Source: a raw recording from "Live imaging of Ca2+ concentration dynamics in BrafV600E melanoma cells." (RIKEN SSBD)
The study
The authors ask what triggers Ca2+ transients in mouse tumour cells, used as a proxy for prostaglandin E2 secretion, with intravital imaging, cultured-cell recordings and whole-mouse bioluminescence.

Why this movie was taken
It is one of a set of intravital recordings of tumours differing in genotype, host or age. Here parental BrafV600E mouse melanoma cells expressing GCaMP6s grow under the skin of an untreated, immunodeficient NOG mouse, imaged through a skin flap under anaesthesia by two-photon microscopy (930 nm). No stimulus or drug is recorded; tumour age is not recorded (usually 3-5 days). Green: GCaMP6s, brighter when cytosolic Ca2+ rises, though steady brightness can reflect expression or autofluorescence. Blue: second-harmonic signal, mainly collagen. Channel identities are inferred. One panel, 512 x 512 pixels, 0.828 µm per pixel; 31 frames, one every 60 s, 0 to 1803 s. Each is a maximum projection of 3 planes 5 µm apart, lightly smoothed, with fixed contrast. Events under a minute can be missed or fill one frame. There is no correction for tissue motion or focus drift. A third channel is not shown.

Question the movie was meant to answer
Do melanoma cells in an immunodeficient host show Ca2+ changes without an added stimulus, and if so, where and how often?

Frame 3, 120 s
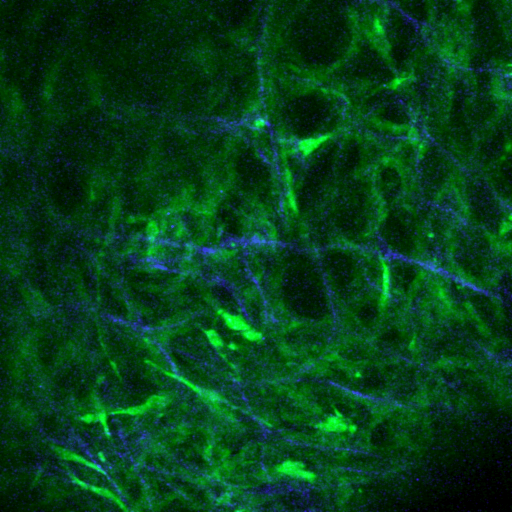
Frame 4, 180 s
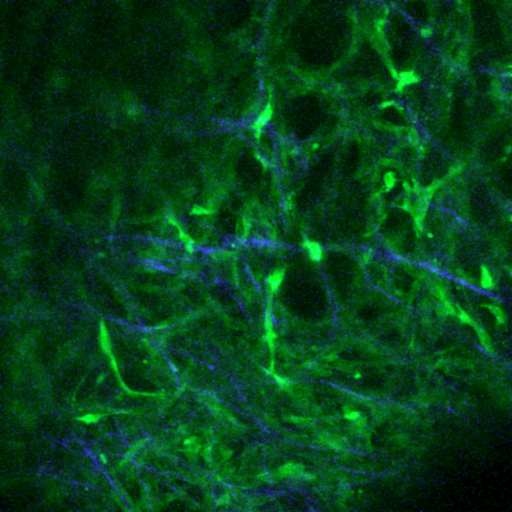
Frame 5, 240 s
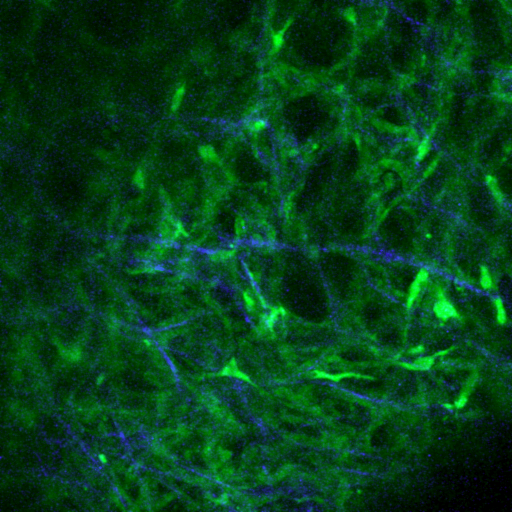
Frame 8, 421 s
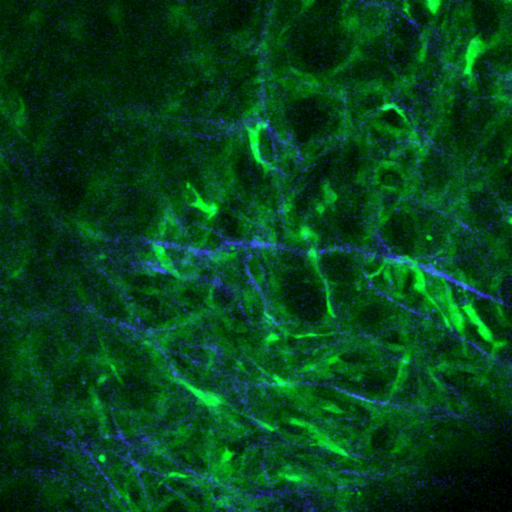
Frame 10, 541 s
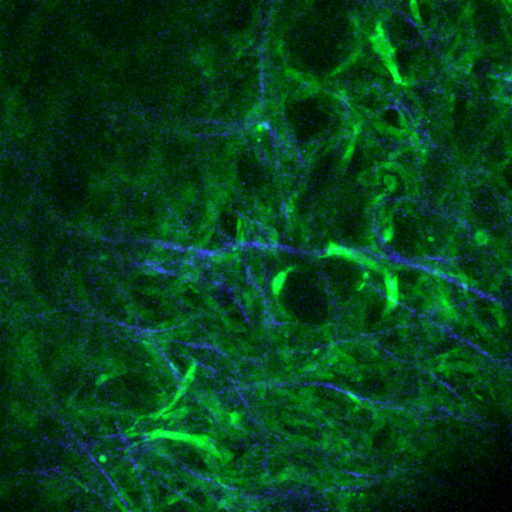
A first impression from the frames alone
A single cell keeps near clock-like five-minute Ca2+ timing, then misses the beat. Seen: this spindle is high at 60, 361, 661, 962 and 1262 s, four successive gaps of five frames, then at 1683 s after seven frames. Established: many cultured cells oscillate over seconds to a few minutes through IP3 receptor release and refilling. Inference: a period this long and this regular in an unstimulated tumour cell in vivo points to a slow reset, such as store refilling, receptor recovery or slow autocrine ligand build-up. Because sampling is exactly one minute, a faster oscillation could be aliased, so the real period may be shorter.

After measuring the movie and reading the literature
Melanoma cells in one tumour pulse, then rest
In one mouse tumour a melanoma cell lit up with calcium every five minutes four times running and then waited seven, and across about 100 cells in that same tumour a second pulse was rare for the first few minutes after a pulse, but two other one-minute movies did not show this rest.

The claim that survives is narrow. In one NOG tumour, 98-109 melanoma cells, depending on threshold, were about three times less likely per minute to fire 2-4 min after a Ca2+ transient than 5-9 min after it. Neither of the other one-minute movies that could be tested shows this significantly: NOG N1 gives a ratio of 0.71-0.76 (P 0.09-0.15), Ptger1-KO 0.80-1.11. The N1 result is not simply a matter of fewer cells, since 14 cells drawn from the main movie almost always pass the regularity test. Tumour age, depth or image quality may differ; this is untested.

The cell that started this is real. Once drift is removed, the same spindle returns at frames 2, 7, 12, 17, 22 and 29, with gaps of 5, 5, 5, 5 and 7 min. Neighbours light in other frames, so motion does not explain it. A bright body at frame 11 looks like another cell. It is 1 of 116 cells with four equal gaps, and a chosen one: random firing with a 2-4 min dead time would give at least one such run in 13-85% of samples. It is weak evidence for a clock.

The population says more. Intervals are more regular than random placement with the same number of events: 52 of 56 cells lie below their own null median at 2 min dead time and 27 of 36 at 4 min. This holds at all three thresholds, and permuting the frames removes the pause. Cells are out of step, so a common frame artefact is unlikely.

Aliasing is unlikely but not excluded in this tumour. In two untreated 6 s movies transients last 53-56 s; 8 of 29 hand-picked cells recurred, after 270-426 s. The clearest fires at 54, 360 and 684 s. Against this, automatic detection found gaps of 132-222 s in four ROIs. Three are dim and rise when the whole frame shifts; one remains an exception. Two gaps of 84-90 s at day 10 were not resolved.

The best account is a slow recovery after each transient followed by a partly random trigger, a known kind of Ca2+ spiking in cultured cells (PMC12373179; PMC2917103). What recovers is not tested; no drug, ligand or PGE2 measurement is present. The probable source paper could not be opened, so its silence is unproven.

The missing tests are an hour of 2-6 s z-stack imaging in at least three tumours with within-cell CV per animal, and then block of SERCA or store-operated entry, asking whether the pause itself changes.

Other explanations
1. Plain random firing with a fixed 2-4 min dead time: rejected in this movie, not rejected in NOG N1; a gradual recovery, or a dead time that varies between cells, remains. About 12%.
2. True clock in the one cell: four equal gaps at one-minute rounding, then seven; 1 picked of 116. About 5%.
3. Aliasing of faster firing: median transient width 53-56 s in two untreated 6 s movies makes it unlikely, about 4%. Against my reading: the automatic pass gave five gaps of 132-222 s in four ROIs of pre-treatment N2 and two gaps of 84-90 s in day 10. Checked in a check: three of the four N2 ROIs are dim (26-50 units against 70-172 in clean cells) and rise near 270 and 460 s, when the whole frame changes (correlation 0.50-0.63 at frames 44-46, 0.68-0.73 at 77-79; median 0.90), so motion is likely there. The fourth (139,38) has a 132 s shoulder that falls only to 0.46 of the peak and a 222 s gap; it is a real exception or a long irregular event. The day 10 gaps were not examined and stand as exceptions.
4. Motion, focus or frame artefact for the target: about 2%; neighbours are dark when it is bright, drift is slow.
5. Cell mix-up: small for the target, though frame 11 rests on my eye. Some automatic footprints are dim or contaminated.
6. A difference in tumour age, depth or image quality makes this movie different from N1: not testable, and quite possible alongside the main explanation.

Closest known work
Nearest opened: PMC12373179, Ca2+ spiking in HEK293: interval = spike duration + refractory period + stochastic part, with slow recovery lowering CV; modelled averages 77-217 s. Same: the kind of process. Differs: agonist-driven culture and model. Left as new: a post-event pause of a few minutes with low interval CV in melanoma cells in one live tumour without an added stimulus.
PMC2917103 (opened): random spikes plus deterministic refractory time; spontaneous astrocyte spiking. Culture and model.
PMC10945702 (opened): frequent Ca2+ transients in melanoma cited; no tumour interval statistics in the passages read; its one-minute counting rule is for other cells.
PMC8533133 (opened): interpeak intervals of spontaneous Ca2+ oscillations in adipose stem cells in vitro; no dead-time test in the passages read.
PMC10754692 (opening only): cumulative refractoriness from store depletion.
Rhythmic Ca2+ activity in glioma is recalled from memory; the search did not return it.

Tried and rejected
My earlier draft counted NOG N1 as repeating the pause; a check does not support that, and I withdraw it. It also said traces between peaks were flat in all recurring cells; (145,30) is irregular. Footprint clustering missed the target as one six-event cell because lit neighbours merge with it; replaced by template matching. A pooled-hazard null was dropped because cells differ in rate; replaced by placement conditioned on each cell's event count. Automatic 3D event lists were not used for intervals: many events start together at frames 45 and 103. Common timing across cells: little sign of it. Day 10 was set aside: 11 of 14 ROIs peak only near 490-540 s.
Could the processing have produced it? The maximum projection of three planes can overlay cells, which would add false short gaps rather than a pause. One-minute sampling rounds gaps and hides shorter ones. Merging consecutive bright frames forces zero at 1 min; the frame-permutation control, which keeps merging, projection and overlap, gives no pause. The 15-frame median baseline leaves one-frame events largely intact.

